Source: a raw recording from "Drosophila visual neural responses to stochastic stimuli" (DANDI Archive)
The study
The authors image neurons of the motion-detection circuit in the optic lobe of living fruit flies during visual stimulation. They alter ion channel expression in single cell types to ask how input timing sets the speed tuning of the direction-selective T4 (light edges) and T5 (dark edges) cells.

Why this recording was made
It is one of many in the collection, and by its label a genetic control, with the driver for Mi1 (an excitatory input to T4) but no manipulation; female fly. T4 and T5 express GCaMP6f, which brightens as calcium rises; two-photon, 930 nm. Left: fluorescence. Right: dF/F against each pixel's 25th percentile in the clip, grey scale from -100% (black) to +476.9% (white). The clip covers 0 to 59.69 s, the first 780 of 12762 raw frames, four averaged per frame (about 0.31 s), timed at the stated 13 Hz; the series header says 3 Hz, taken to be an error. The session included isolated bars, but stimulus times are not stored. Scale and orientation are unknown. Frames appear already motion-corrected; 157 raw frames were shifted back, so black margins and jumps can occur. Bleaching is uncorrected. Stripes or uniform flicker are probably stray stimulus light. The clip was not chosen for its content and may be uneventful.

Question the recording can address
Does T4/T5 calcium signal change during the clip, and if so where and when?

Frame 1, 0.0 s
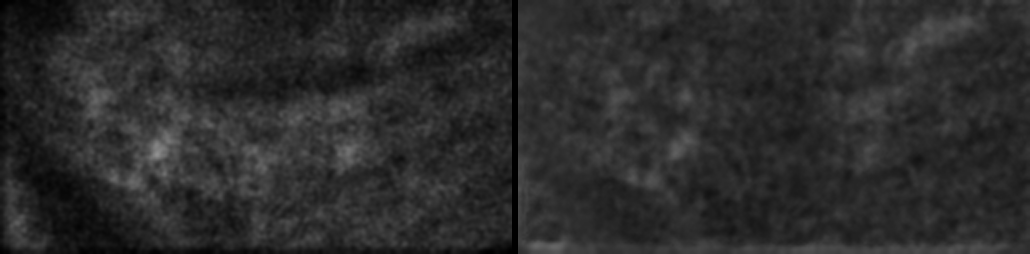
T4 and T5 neurons are the fly's first strongly direction-selective cells. T4 dendrites in the medulla compare excitatory inputs, including Mi1, with differently timed and inhibitory inputs from neighbouring points in visual space, so light edges moving one way drive them best; T5 does the same for dark edges in the lobula. In other work, their axons sort by preferred direction into four lobula plate layers, and calcium entering active processes brightens GCaMP6f. Mi1 carries a driver but no channel manipulation here, so the motion circuit should respond normally, giving a reference for how input timing sets speed tuning.

The labelled processes form a mottled neuropil crossed by a long dark seam and bordered by a darker gap, probably boundaries between layers or neuropils. I would guess these are lobula plate terminals, but the frame alone cannot separate T4 from T5 or assign layers.

Most of the tissue is near its resting calcium, with dF/F close to the dark grey that marks zero. A few small clusters and an elongated band beyond the seam sit modestly above their own baseline, which suggests weak local activity, though a single noisy frame cannot show whether it is rising or fading. The close-up region has no distinct active process.

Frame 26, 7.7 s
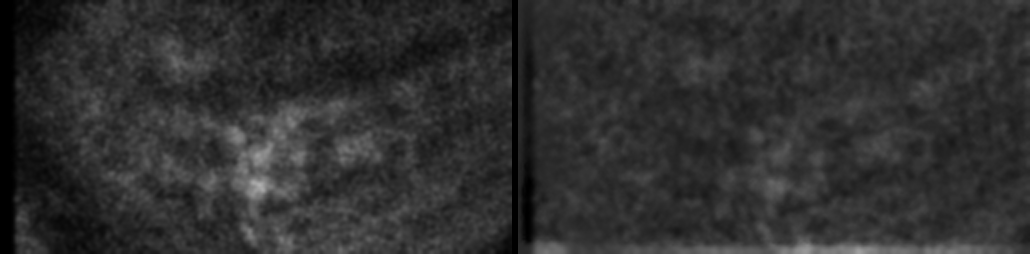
The T4/T5 population shows patchy, changing signal rather than one shared rise. If these patches are calcium, different small groups of processes are probably active at different times, as expected in a retinotopic array where each cell watches a small part of visual space.

The clearest candidates are very brief. At 0.9 s two clusters below the seam, joined by a curved process, stand out in fluorescence and dF/F (locally up to about 125%), and by 2.5 s little of them is left. At 5.2 s a compact pair nearby reaches about 150% and is gone by 5.8 s, a pace GCaMP6f could follow. A patch beyond the seam comes and goes from 0.6 to 3.7 s. The band seen at the start has faded.

By 7.7 s a branched cluster beside the earlier pair is bright, yet its dF/F is modest, so much of that brightness is probably its usual baseline. Sharp and blurred frames nearly alternate, so the tissue is probably moving through focus and single-frame flashes could be depth changes. Without stimulus times, visual drive and spontaneous activity remain indistinguishable.

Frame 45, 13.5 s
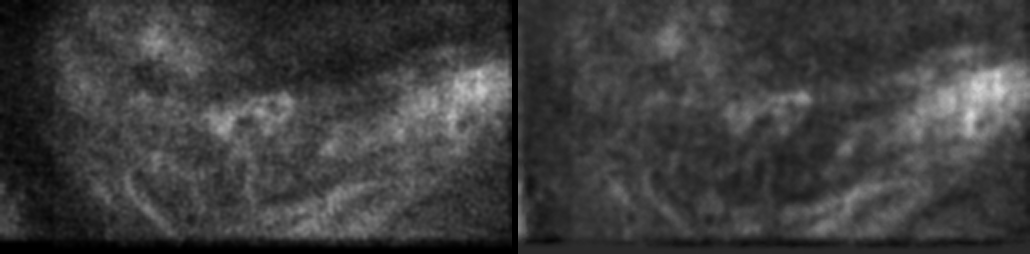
The T4/T5 population now gives its strongest local signals so far, and they travel in two directions along two different strips. From 8.0 s processes just below the seam are active, first at the outer end, far from the dark border, then also mid-strip by 8.6 s. The outer end fades while the peak shifts toward the border, a loose progression that lasts until about 10.5 s. A compact cluster nearer the border is active from 9.2 s, and a patch beyond the seam from 9.8 s.

A much clearer wave then runs the opposite way along an arc deeper below the seam. It starts near the border at 11.4 s, passes the middle of the arc at 12.0 to 12.3 s and reaches the outer end by 13.5 s, with dF/F above 400% at its peak and each stretch dimming behind it.

This order is what I would expect if a moving edge excited neighbouring retinotopic terminals in turn, and the two strips may be layers preferring opposite directions. Both are guesses without stimulus times. The brain needs no large correction meanwhile, and the order holds through sharp and blurred frames, so movement explains the wave poorly.

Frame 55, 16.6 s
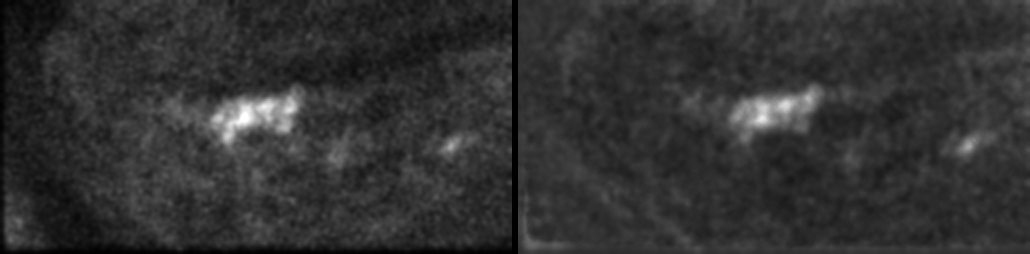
The T4/T5 wave leaves the arc, a quiet spell follows, and then a new, tightly local response begins. The outer end is still strongly raised at 13.8 s, weaker by 14.2 s and fades over the next second. That suits GCaMP6f decaying after the last terminals in the row have fired, although a large motion correction from 13.8 s makes the exact decay unreliable.

The later response stays in place. The upper arch of the branched cluster below the seam is only faintly raised at 15.7 and 16.0 s, then brightens sharply by 16.6 s to nearly 300% dF/F, keeping its outline while the cluster's lower part and the surrounding neuropil stay near baseline. Its high dF/F shows that it can rise well above its own resting brightness. A small, separate group toward the outer end also stands out at 16.6 s. They probably belong to different retinotopic positions or direction layers driven close together in time, though the stimulus is unknown.

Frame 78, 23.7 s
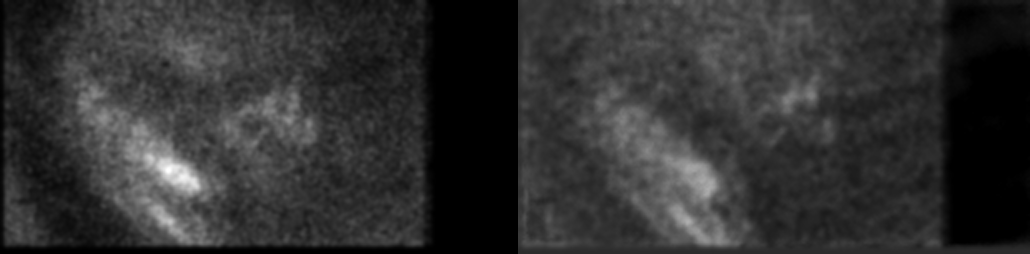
The T4/T5 response in the arch decays only part of the way. Its dF/F falls by more than half between 16.6 and 17.8 s, a pace that suits GCaMP6f as calcium is cleared, but the arch is still moderately raised at 19.1 and 20.3 s. The small outer group fades sooner. A strip on the far side of the seam is raised from about 18.2 s, is strongest until 19.4 s and is nearly gone by 20.3 s, so terminals across the seam became active later, perhaps in another direction layer.

From 21.2 s the evidence weakens as the cluster blurs, and from 22.5 s large motion corrections come in, with patches beyond the seam raised. At 23.4 s processes beside the dark border stand out, and by 23.7 s two parallel oblique bands there are bright in fluorescence and raised in dF/F. The brightest part lies on the arc, close to where the wave at 11.4 s began, so a second wave may be starting. Displaced tissue measured against the wrong pixel baselines could add to the bands, so I would call this probable only.

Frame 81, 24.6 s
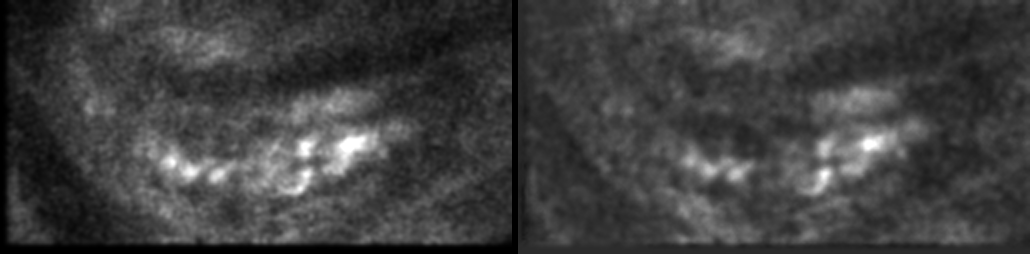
T4/T5 processes carry a second wave along the arc, in the same direction as the one about 12 s earlier and at a similar pace. A compact pair of clusters near the border is brightest at 24.0 s, where the brightest part of the bands lay at 23.7 s, then dims but stays recognizable. The middle of the arc brightens at 24.3 s, and by 24.6 s the strongest dF/F lies farther toward the outer end, with a weaker parallel strip nearer the seam.

The rest of the oblique bands disappears by 24.0 s as the motion correction shrinks, so their extent probably owed much to displaced tissue. The advance does not: from 24.3 s the brain is back in place, and by 24.6 s the seam and fine texture are sharp, so high dF/F here probably reflects calcium above rest.

A moving edge driving retinotopic neighbours in turn could produce this order. That it repeats along the same path is hard to explain by tissue drifting back into focus. The parallel strip might be another direction layer.

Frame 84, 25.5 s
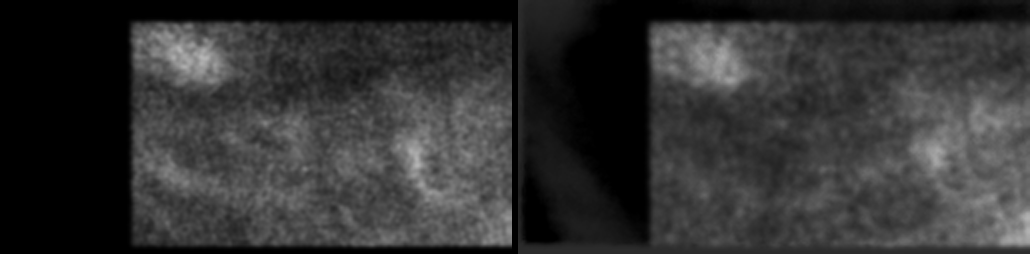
The T4/T5 wave moves farther outward along the arc, which strengthens the case for retinotopic neighbours being driven in turn. The central processes that led at 24.6 s are close to baseline by 25.2 s, when a compact outer cluster with a thin attached process is active instead, and the parallel strip near the seam has also moved outward. The 24.9 s frame is blurred, but seam and fine texture are back at 25.2 s, so defocus does not easily explain the handover. A moving edge is my guess for the drive.

Beyond the seam, a separate patch is weak at 24.6 s, brighter from 24.9 s and still rising at 25.5 s, perhaps terminals in another direction layer.

By 25.5 s the brain has lurched again: a large correction leaves a wide empty margin and the processes blur. The outer cluster therefore cannot be read closely here, but the raised dF/F now spreads beyond it toward the outer end of the arc, where the wave would go next. Movement may contribute to that spread.

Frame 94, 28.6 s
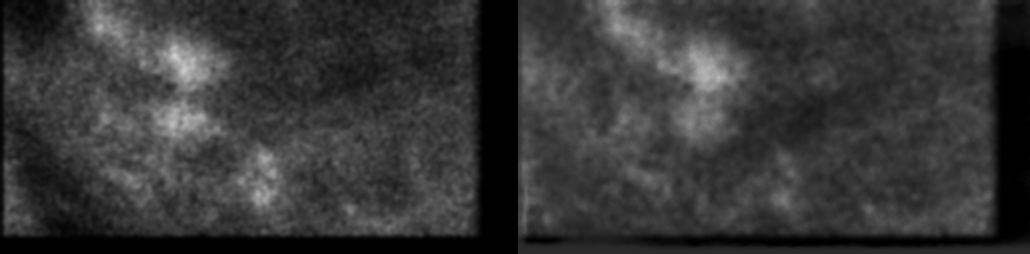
T4/T5 activity completes its run along the arc and then persists in a patch beyond the seam. At 25.8 s, back in focus, the strongest arc signal is at the outer end, and the outer cluster passed at 25.2 s weakens steadily until 27.7 s while nearby processes remain visible. The motion correction changes little from 25.5 to 26.8 s, so falling calcium behind the wave is plausible.

The patch beyond the seam resolves into two lobes, is strongest around 26.5 to 27.1 s, and remains raised. About 3 s is longer than most earlier responses here, which could mean prolonged or repeated drive, or tissue at another depth measured against the wrong baseline. A second cluster below it, on the near side of the seam, is absent at 27.1 s but bright in fluorescence and raised in dF/F by 27.7 s, probably a new local response that is stronger still at 28.3 s. The central processes also brighten, more modestly.

Around 28.0 s the brain shifts back and blurs. Both clusters survive the move, but the oblique band leading from the patch at 28.6 s may simply be newly exposed tissue.

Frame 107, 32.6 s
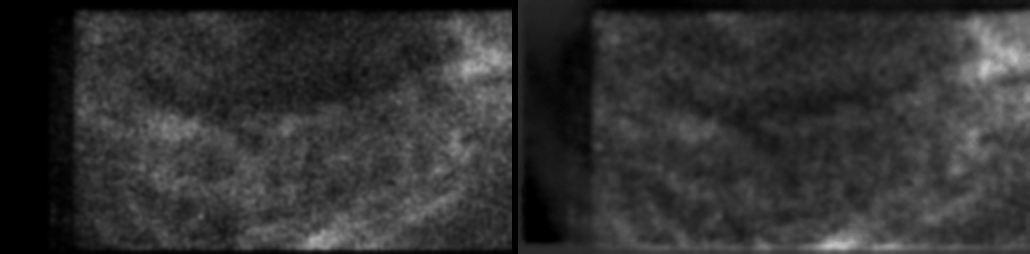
T4/T5 activity shifts from the patch beyond the seam back to the outer arc. The two-lobed patch and the oblique band leading from it fade between 28.6 and 29.8 s. Because the band survives the brain's return at 29.2 s, newly exposed tissue explains it less well than I suggested.

A row of outer processes then becomes active: barely visible at 29.8 s, clear by 30.8 s and resolved into three evenly spaced clusters at 31.4 s, when the cluster just below the seam is also at its brightest. I would guess the row contains terminals from neighbouring retinotopic columns, driven almost together, as a bar lying along them might do. Sharper focus at 31.4 s probably exaggerates the rise, since fine processes elsewhere brighten too.

By 32.0 s the row blurs and the cluster below the seam is fading. At 32.3 s, with the brain still in place, processes at the outer end of the strip along the seam become strongly active. This patch dominates at 32.6 s, when another large motion correction leaves a wide margin. Because the rise came first, calcium is the better reading, though the correction may distort its shape.

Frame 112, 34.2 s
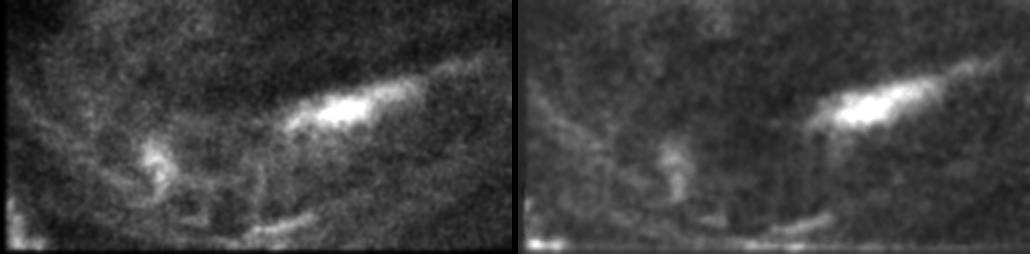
The T4/T5 processes produce one of the strongest local responses so far, and it travels inward, toward the dark border, along the strip just below the seam. An outer cluster is brightest at 32.9 s. Its inner neighbour, faint then, dominates by 33.5 s, and by 34.2 s the peak lies farther inward while the outer end has faded. The first two clusters hold their places as the brain returns around 33.5 s, so their handover is probably calcium rising and being cleared in neighbouring terminals. Peak dF/F exceeds 400% while most nearby neuropil stays near baseline. An edge or bar sweeping across their receptive fields in order is my guess.

The travel is opposite to that of the two waves along the arc around 12 and 24 s, and on a different strip, as layers preferring opposite directions would respond.

A separate compact cluster near the border brightens from 33.8 s, less strongly. The same cluster was active from 9.2 s, during the earlier activity of this strip, so it may be driven by the same kind of stimulus.

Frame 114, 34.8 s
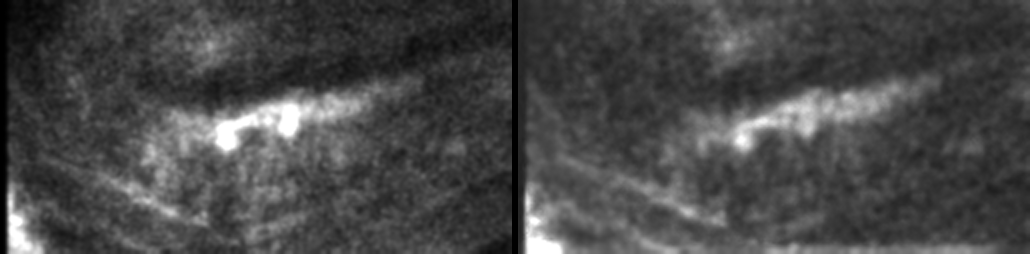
The T4/T5 response keeps travelling inward along the seam, now as a broader, weaker band. At 34.5 s a compact cluster just inside the earlier peak brightens while the outer part dims. By 34.8 s the strongest dF/F lies at a new cluster farther inward, joined to the previous one by a thin process. Fading behind a moving peak suits GCaMP6f decay in terminals excited earlier, and the sweep has now passed through neighbours for about 2.5 s, which supports successive retinotopic drive, perhaps by a moving edge or bar.

The two clusters are very bright in fluorescence, but the outer one has only modest dF/F by 34.8 s, so much of its brightness is probably resting signal.

Depth also changes: the frame at 34.5 s is blurred, and by 34.8 s the compact cluster near the border has lost its outline while an oblique fine process appears nearby. Part of the inward step may therefore be other tissue entering focus. A patch beyond the seam is raised moderately and may be starting to respond.

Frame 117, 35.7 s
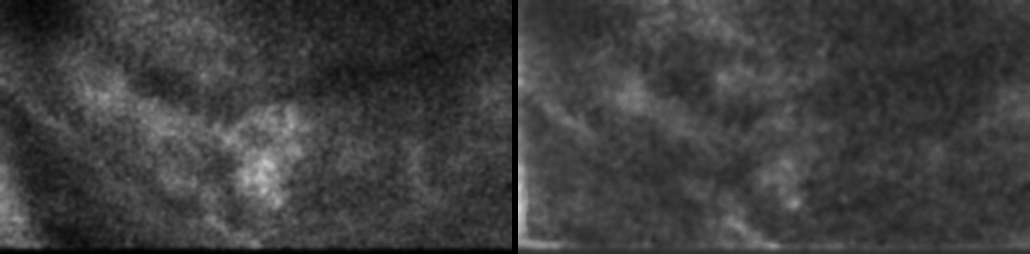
The T4/T5 response completes its run along the seam: it passes the middle of the neuropil and continues toward the dark border. By 35.1 s the strongest dF/F lies past the cluster that led at 34.8 s, and by 35.4 s it has moved on again, while the two previously bright clusters and their band are much reduced. Focus is sharp at 35.4 s, so calcium clearance explains that fading better than blur does.

The strip has thus carried a one-way sweep of about 3 s from its first rise at 32.3 s, the best case yet for retinotopic neighbours excited in order. Several other control flies in this collection also show activity crossing their fields at about this recording time, so a shared stimulus, probably a moving edge, is likelier than spontaneous activity. Depth changes could still distort individual steps.

The branched cluster reappears with modest dF/F, so it is probably mostly resting brightness returning to focus. A small spot beyond the seam brightens at 35.4 s. By 35.7 s the tissue blurs, so neither its loss nor the fading of the sweep's leading end is reliable evidence of falling calcium.

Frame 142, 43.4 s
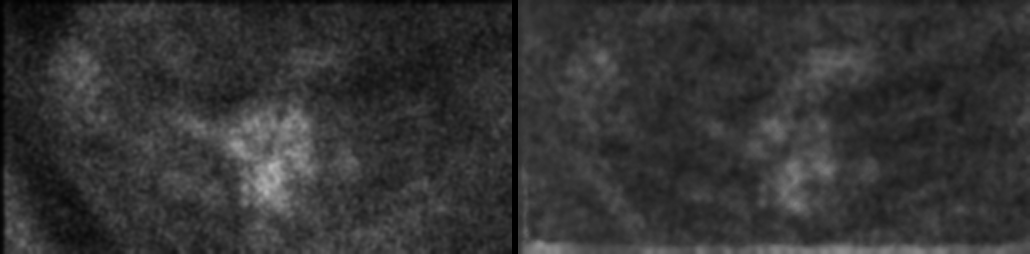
After the sweep, the T4/T5 processes fall largely quiet except below the seam. An arched cluster, the upper part of the branched cluster, is raised at 36.6 to 37.2 s and weakens through 39.4 s, while the lower part is nearly absent. A long, fine process sharp at 38.2 s and faint by 39.4 s may be passing through focus.

The arch then brightens sharply at 40.0 s, to nearly 300% dF/F, and is down again by 40.6 s. That is fast enough for a GCaMP6f transient, but the lower cluster takes over at the same time. By 40.9 s this lower cluster, a patch beyond the seam and two groups nearer the dark border are raised in both fluorescence and dF/F. Perhaps different direction layers or retinotopic positions were driven together, but their order is unresolved.

The exchange repeats: the lower cluster fades by 42.2 s, the arch is bright from 42.5 to 43.1 s, and at 43.4 s the lower cluster returns as the arch dims and blurs. Such trading of places probably reflects different depths coming into view, so neither part's rise is secure evidence of calcium.

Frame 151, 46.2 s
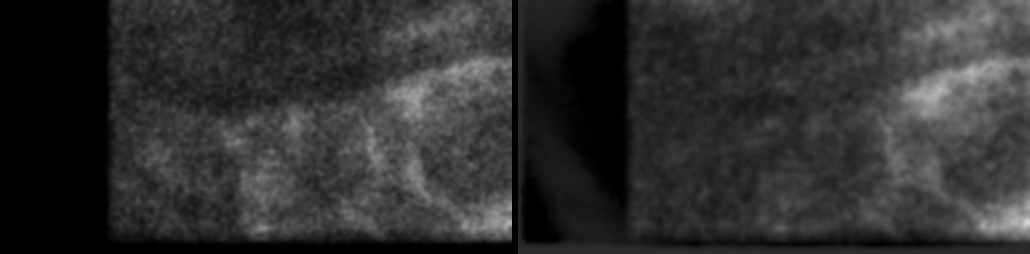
The T4/T5 processes first trade signal between the arch and the lower cluster once more, then a strong response begins at the outer end of the strip, farthest from the dark border. The arch rises from 44.3 to 44.9 s and fades by 45.5 s, while the lower cluster does the opposite, so changing depth probably explains much of both. A patch beyond the seam is raised at 44.3 s and mostly lost by 44.9 s.

The outer end is near baseline at 44.9 s, becomes clearly raised at 45.2 s and strong at 45.5 s, and peaks at 45.8 s above 400% dF/F. All this precedes the large motion correction, so it is probably calcium, in the place where the sweep at 32.3 s also began. By 46.2 s the strongest part of the strip lies a little closer to the border, as if a new sweep were under way. A long band and looping processes appear at that moment as the brain lurches, so the shape of the active tissue there is uncertain.

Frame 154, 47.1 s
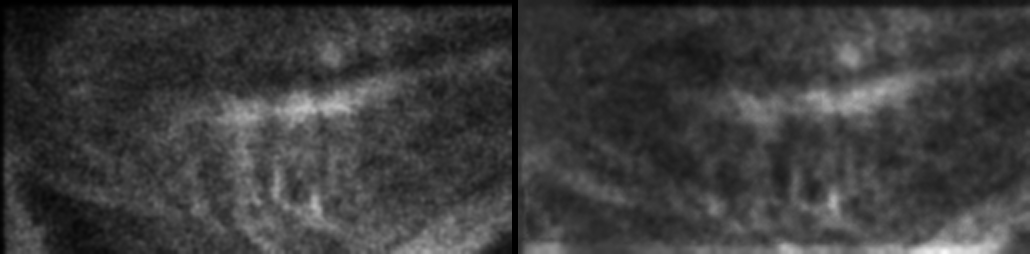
The T4/T5 response along the seam travels from the outer end toward the middle of the neuropil, following the route and direction of the sweep about 13 s earlier, and it outlasts the brain's return. Between 46.2 and 46.5 s the strongest dF/F moves from an outer band to neighbouring tissue closer in, while the size of the motion correction barely changes. The looping processes vanish at the same step, however, so a depth change contributes. The doubled band at 46.8 s is probably two positions of the brain averaged together.

By 47.1 s the seam and fine processes are back, yet the band is still raised, and a second cluster nearer the dark border, only faintly raised at 46.5 s, has joined it. Calcium therefore probably accounts for most of the progression. As in the earlier sweep, I would guess that a moving edge drives retinotopic neighbours in turn.

A compact spot beyond the seam is also raised at 46.8 and 47.1 s, perhaps terminals of another direction layer.

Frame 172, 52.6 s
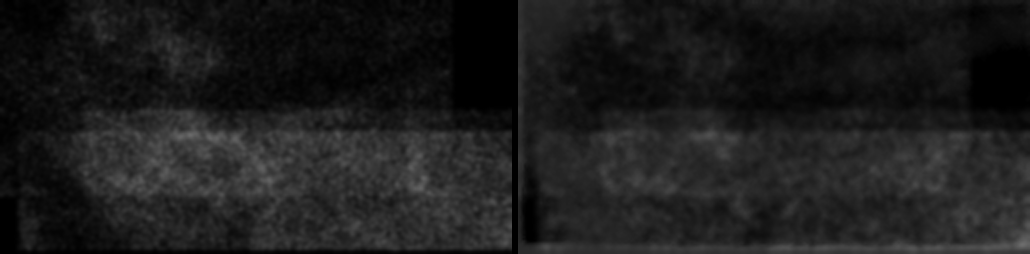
The T4/T5 sweep probably runs out at the border end of the strip, and other processes then become active while the brain lurches more often. By 47.7 s the mid-strip band has weakened and a faint signal lies closer to the dark border. By 48.9 s the mid-strip is low, although seam and fine processes are sharp, and a compact group beside the border is raised, where the sweep would end. That last step is slower and weaker than in the earlier sweep, and a branched process appearing at the same time shows that depth has changed too.

A spot at the outer end is also raised at 48.9 s. By 51.7 s two lobes beyond the seam, only weakly raised before, are among the strongest signals, and a thin band runs along the seam to the outer end. The in-focus tissue around both stays near baseline, which favours local calcium rises, perhaps in two direction layers. Blurred, displaced tissue in between hides their order, so I would not call this another sweep.

At 52.6 s several brain positions and empty margins are averaged together, so the widespread dimming does not show falling calcium.

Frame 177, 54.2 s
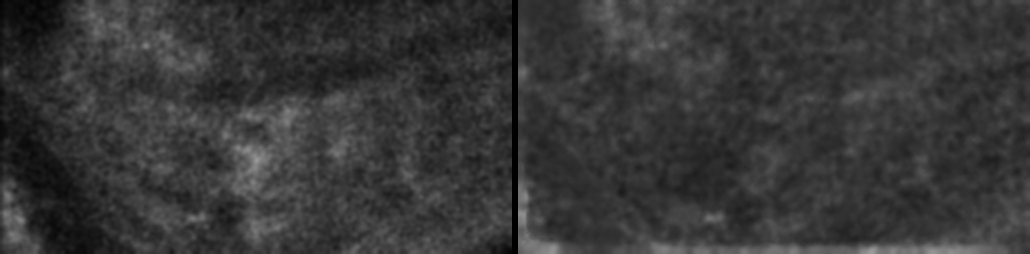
The T4/T5 population gives a short local response close to the dark border, then settles toward rest. A compact cluster just below the seam is raised at 52.9 s, prominent in dF/F at 53.2 and 53.5 s, weak by 53.8 s and near baseline by 54.2 s. It holds its place as the large motion correction disappears around 53.5 s, so a calcium rise followed by clearance is plausible, although blur at 53.2 and 53.8 s prevents reliable timing.

The lobes beyond the seam are also raised at 52.9 s, soon after the dimmed frame at 52.6 s, which confirms that this dimming was not calcium loss. Their dF/F weakens through 54.2 s, but part of that follows changing focus.

The branched cluster comes back bright at 53.8 s with only modest dF/F, and by 54.2 s it is almost at baseline while still bright, as expected of resting signal returning to focus. A tiny spot farther from the seam is raised at 54.2 s, too small to call a response.

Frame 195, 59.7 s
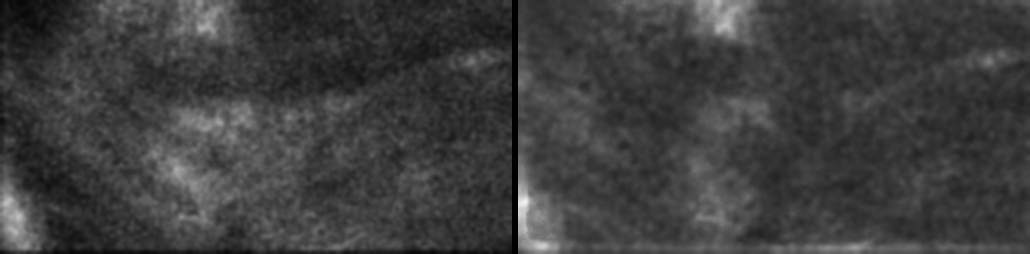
The T4/T5 population rests for about 2 s, then becomes active in several places. Through 56.0 s most dF/F stays near baseline. From 57.2 s the outer end of the strip below the seam is raised, joined by mid-strip at 57.5 s. Mid-strip peaks at 58.2 s and then fades while the signal shifts toward the border until 59.4 s. A compact cluster near the border is active from 58.2 s, and a patch beyond the seam, weak at 58.8 s, is bright in fluorescence and dF/F by 59.4 and 59.7 s; its decay is not recorded.

The same four groups appeared in the same order between 8.0 and 9.8 s, which suggests that a similar stimulus returned and that depth changes are not the main cause.

Long parallel processes farther from the seam appear at 56.9 s and sharpen and blur with focus. They may be neurites rather than responding terminals.

Overall, the T4/T5 terminals are mostly quiet between brief waves: outward along the arc around 11.4 to 13.8 and 23.7 to 25.8 s, and the opposite way along the seam around 32.3 to 35.4 and 45.2 to 48 s. Moving edges are the likely drive, though none is recorded.

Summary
T4 and T5 compare differently timed inputs from neighbouring points in space, so light edges (T4) or dark edges (T5) moving one way excite them best. In other work, their axons sort by preferred direction into four lobula plate layers (PMC5435463). GCaMP6f brightens when calcium enters active processes.

Here the T4/T5 processes stayed mostly near rest between brief waves. Along an arc below the seam, activity ran away from the dark border twice, at 11.4 to 13.8 s and 23.7 to 25.8 s. Along a strip next to the seam it ran the opposite way at 32.3 to 35.4 s and 45.2 to about 48 s. The strip was also active, with a looser progression, at 8.0 to 10.5 s and 57.2 to 59.4 s, each time joined by a cluster near the border and a patch beyond the seam. Other local signals included an arch below the seam at 16.6 s, a patch beyond the seam around 27 s and an outer row at 31.4 s. The brain lurched at times, and sharp and blurred frames nearly alternated.

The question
Yes, very probably. T4/T5 calcium changes in small groups of processes on both sides of the seam. The best evidence is the four waves: each crosses most of the imaged strip in about 2 to 3 s, dims behind its peak, locally reaches a few hundred percent dF/F, and repeats its path about 12 to 13 s later. The first wave and much of the third run without a large motion correction.

The drive is probably visual. Stimulus times are not stored, but other control flies of this collection show waves at nearly the same recording times, and in three of them most waves reverse direction between the early and late pairs as they do here.

Details at 23.7, 46.2 and 52.6 s are unreliable because displaced tissue is compared with the wrong baselines, and from 40 to 45 s the arch and the cluster below it trade brightness as depth changes. The movie cannot separate T4 from T5, identify layers, show the stimulus or test speed tuning.

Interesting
1. Waves shared by different flies suggest a common stimulus sequence, probably edges crossing the screen, with successive waves in one direction perhaps being a light and a dark edge. I am confident of the order here and fairly confident that it is visually driven. Aligning motion-tracked terminals with stimulus times and edge polarity would test it.

2. The dominant strip changes with direction: the arc carries the outward waves and the strip along the seam the returning ones. They might be layers preferring opposite directions. Confidence is moderate, because a weaker strip near the seam also moved outward at 24.6 to 25.2 s and depth varies. Edges moved in four directions, with anatomically marked layers, would test it.

3. Several strong signals arise near brain lurches (24, 32.6 and 46 s), but two of them began before the lurch, so movement did not simply create them. The stimulus might trigger movement, or a change in behavioural state, which alters responses of motion-sensitive neurons in other studies (PMC3810598), might coincide. A calcium-insensitive red marker, volumetric imaging and a camera on the fly would separate these.

